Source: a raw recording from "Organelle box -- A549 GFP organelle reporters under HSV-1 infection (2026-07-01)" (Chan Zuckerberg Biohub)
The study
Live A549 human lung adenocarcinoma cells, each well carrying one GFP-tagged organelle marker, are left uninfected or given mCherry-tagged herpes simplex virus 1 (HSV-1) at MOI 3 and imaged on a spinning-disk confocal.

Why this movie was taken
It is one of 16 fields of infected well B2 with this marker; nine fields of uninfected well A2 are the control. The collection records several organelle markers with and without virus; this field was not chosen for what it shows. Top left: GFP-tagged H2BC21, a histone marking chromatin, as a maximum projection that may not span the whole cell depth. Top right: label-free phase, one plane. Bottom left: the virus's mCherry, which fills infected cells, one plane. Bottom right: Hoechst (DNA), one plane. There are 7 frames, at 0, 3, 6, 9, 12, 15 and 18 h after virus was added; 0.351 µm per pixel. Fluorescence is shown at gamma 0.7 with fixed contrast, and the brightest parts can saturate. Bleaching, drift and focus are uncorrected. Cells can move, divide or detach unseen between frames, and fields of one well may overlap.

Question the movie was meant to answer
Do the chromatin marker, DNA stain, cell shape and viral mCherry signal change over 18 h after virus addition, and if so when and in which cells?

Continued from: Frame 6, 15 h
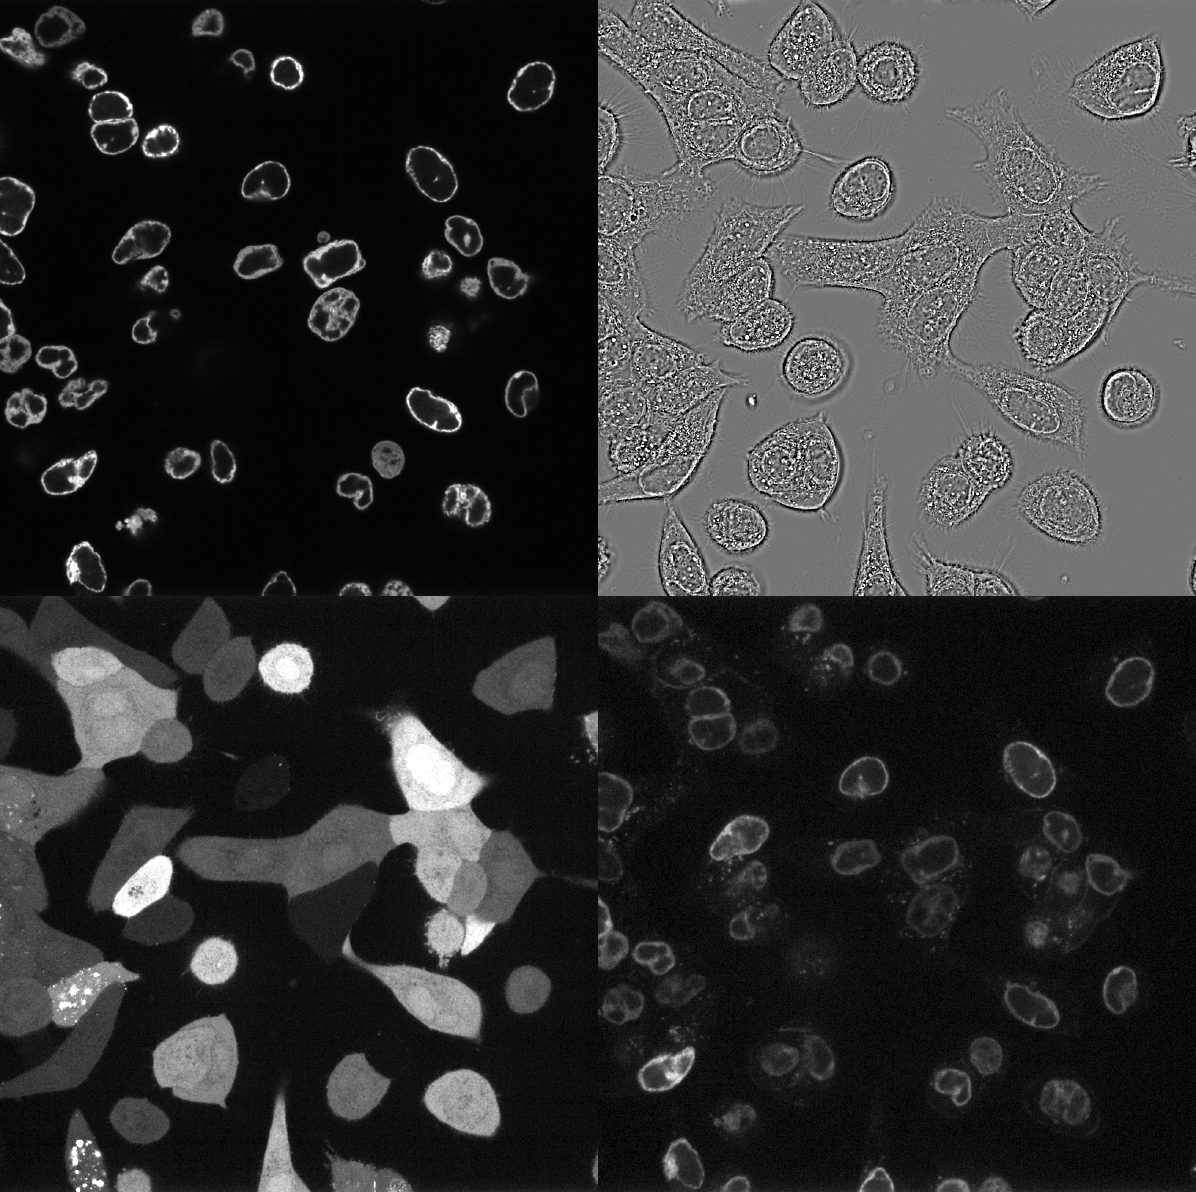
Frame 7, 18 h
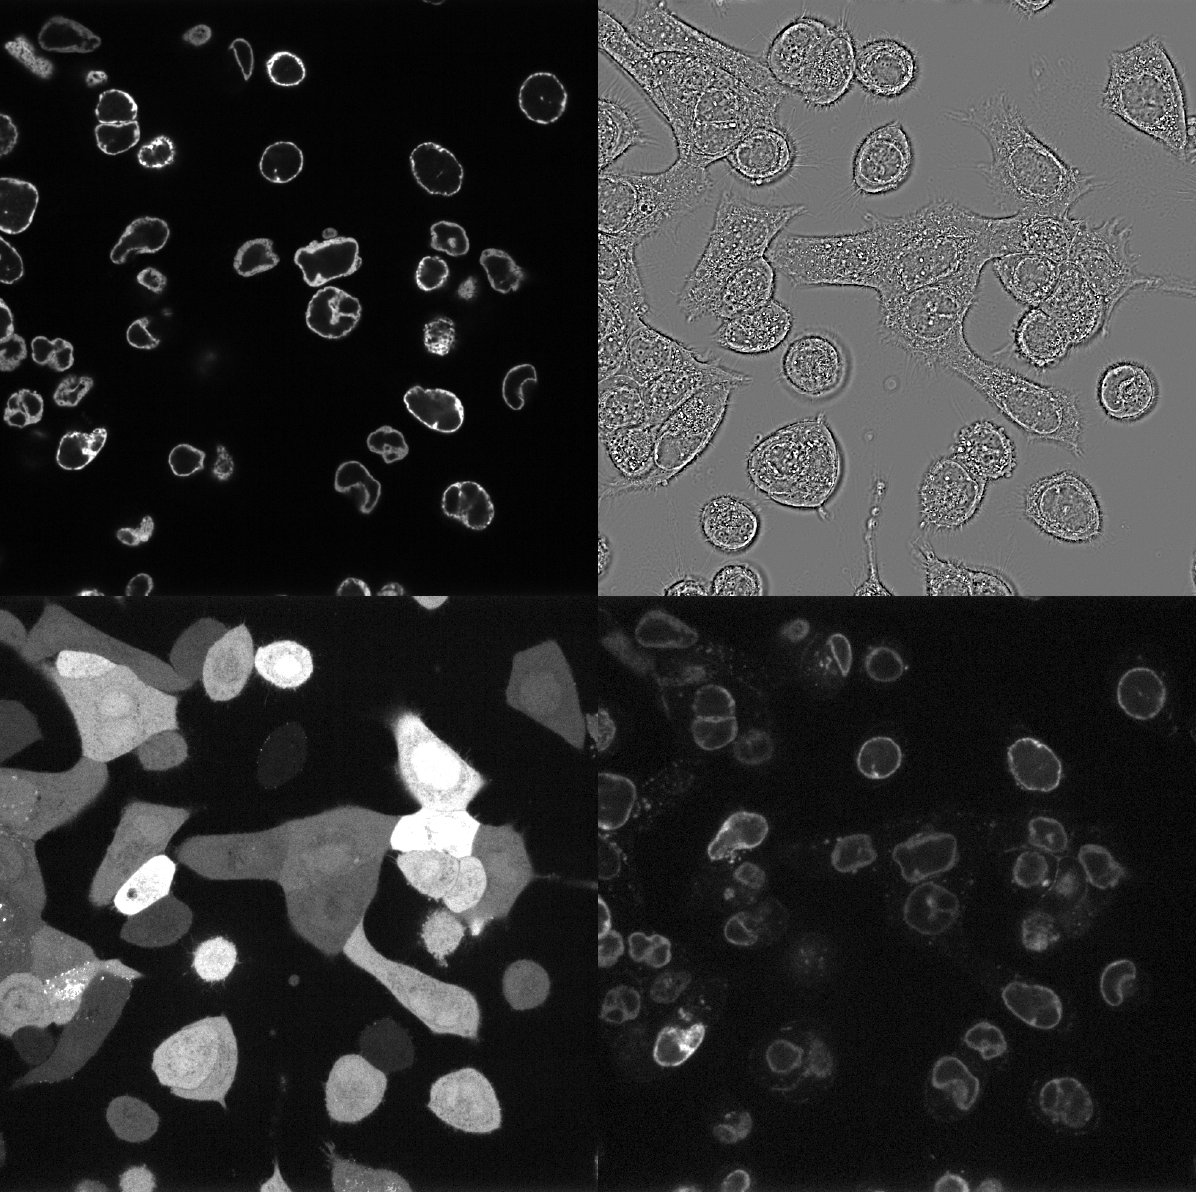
By 18 h virtually every visible cell is expressing virus, and the last holdout has joined. The rounded cell near the lower edge now has faint mCherry, and its filled nucleus has opened into H2B-poor compartments with matching Hoechst. The late central nucleus has progressed from several compartments to a large cavity crossed by a few chromatin bridges, further support for merging replication compartments. Its cell went from faint to about three quarters of its neighbour's mCherry across a sharp boundary, and the step between the original central pair has widened, so each of these cells is probably expressing on its own. The steep riser in the right-hand cluster is now among the brightest cells.

Adhesion is failing in some cells: a spread, elongated cell at the lower edge has withdrawn, leaving a beaded process, probably as its cytoskeleton and contacts collapse. One of the cells with mCherry puncta is gone from the lower edge, either detached or moved out of view. In the overlapping pair of lower cells, one hollow nucleus has shrunk into a clump, perhaps late nuclear collapse or tilting. The blebbing cell still holds mCherry, so it has not lysed. An isolated cell remains dim despite complete hollowing.

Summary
HSV-1 replicates in the nucleus, where, in other work, viral DNA factories enlarge, coalesce and displace H2B to the margin (PMC6832731). At 0 h these cells have chromatin meshes (H2B) and no detectable mCherry. At 3 h one edge cell shows faint mCherry and a rimmed nucleus. By 6 h about thirteen cells express mCherry, several have H2B-poor cavities, and many cells have retracted or rounded. By 9 h about twenty clearly express, and about half the nuclei are largely hollow. By 12 h close to forty of 43 nuclei lie in expressing cells. At 15–18 h the last meshed nuclei open and cavities merge, leaving virtually every visible cell positive and most nuclei as rims, bridges or clumps. Hoechst rims match H2B, so DNA and histones appear to move together. mCherry is modestly enriched in many hollow nuclei from 9–12 h, without clear later growth. The spread in timing probably reflects entry time, viral dose and cell state; in another lung cancer line, cell-cycle stage and local density affected which cells began expression (PMC5676043). Most cells stay attached, though a few withdraw, bleb or vanish, so takeover largely precedes death.

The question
Yes, all four change. H2B and Hoechst shift to the nuclear rim in one cell at 3 h, several at 6 h, about half by 9 h and nearly all by 18 h. mCherry appears at 3 h, spreads from 6 h and brightens to the end. Cell retraction begins in a few cells by 3 h and is marked by 6–9 h, partly before reporter: covered area falls from about 86% to 64%. Two fields of uninfected well A2 show none of this: nuclei stay meshed, divisions continue, and cells spread from about 65% to at least 90% cover. Here no mitosis is seen after 3 h. The contrast supports viral cause, though it rests on one control well, and three-hour gaps blur onset. Hoechst also dims in A2, so dye loss or bleaching explains much of the dimming, but not the rims.

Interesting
1. *Chromatin displacement is uncoupled from reporter level.* An isolated cell is dim yet fully hollow at 18 h. Reporter expression may lag replication, or host shutoff may limit it. I am confident of the pattern, not the cause. Test: label viral DNA or ICP8, image every 15 minutes, and block replication with acyclovir.

2. *Late starters rise steeply while touching cells keep separate mCherry levels.* The late central cell brightens about sevenfold from 15 to 18 h, and a cell in the right-hand cluster more than sixfold from 12 to 15 h, yet boundaries persist. The large lower mass is probably two overlapping cells. Fusion is therefore unlikely in these cases; added dose from neighbours' progeny is a guess. Test: mix differently coloured cells, bleach one partner, or neutralise extracellular virus.

3. *A few cells concentrate mCherry in puncta.* Puncta are visible at 9 h and large at 15 h; by 18 h one such cell has gone and another has smaller puncta. Lysosomal or autophagic uptake is moderately likely; a link to cell loss is a guess. Test: label LAMP1 and LC3, add bafilomycin and a death dye.

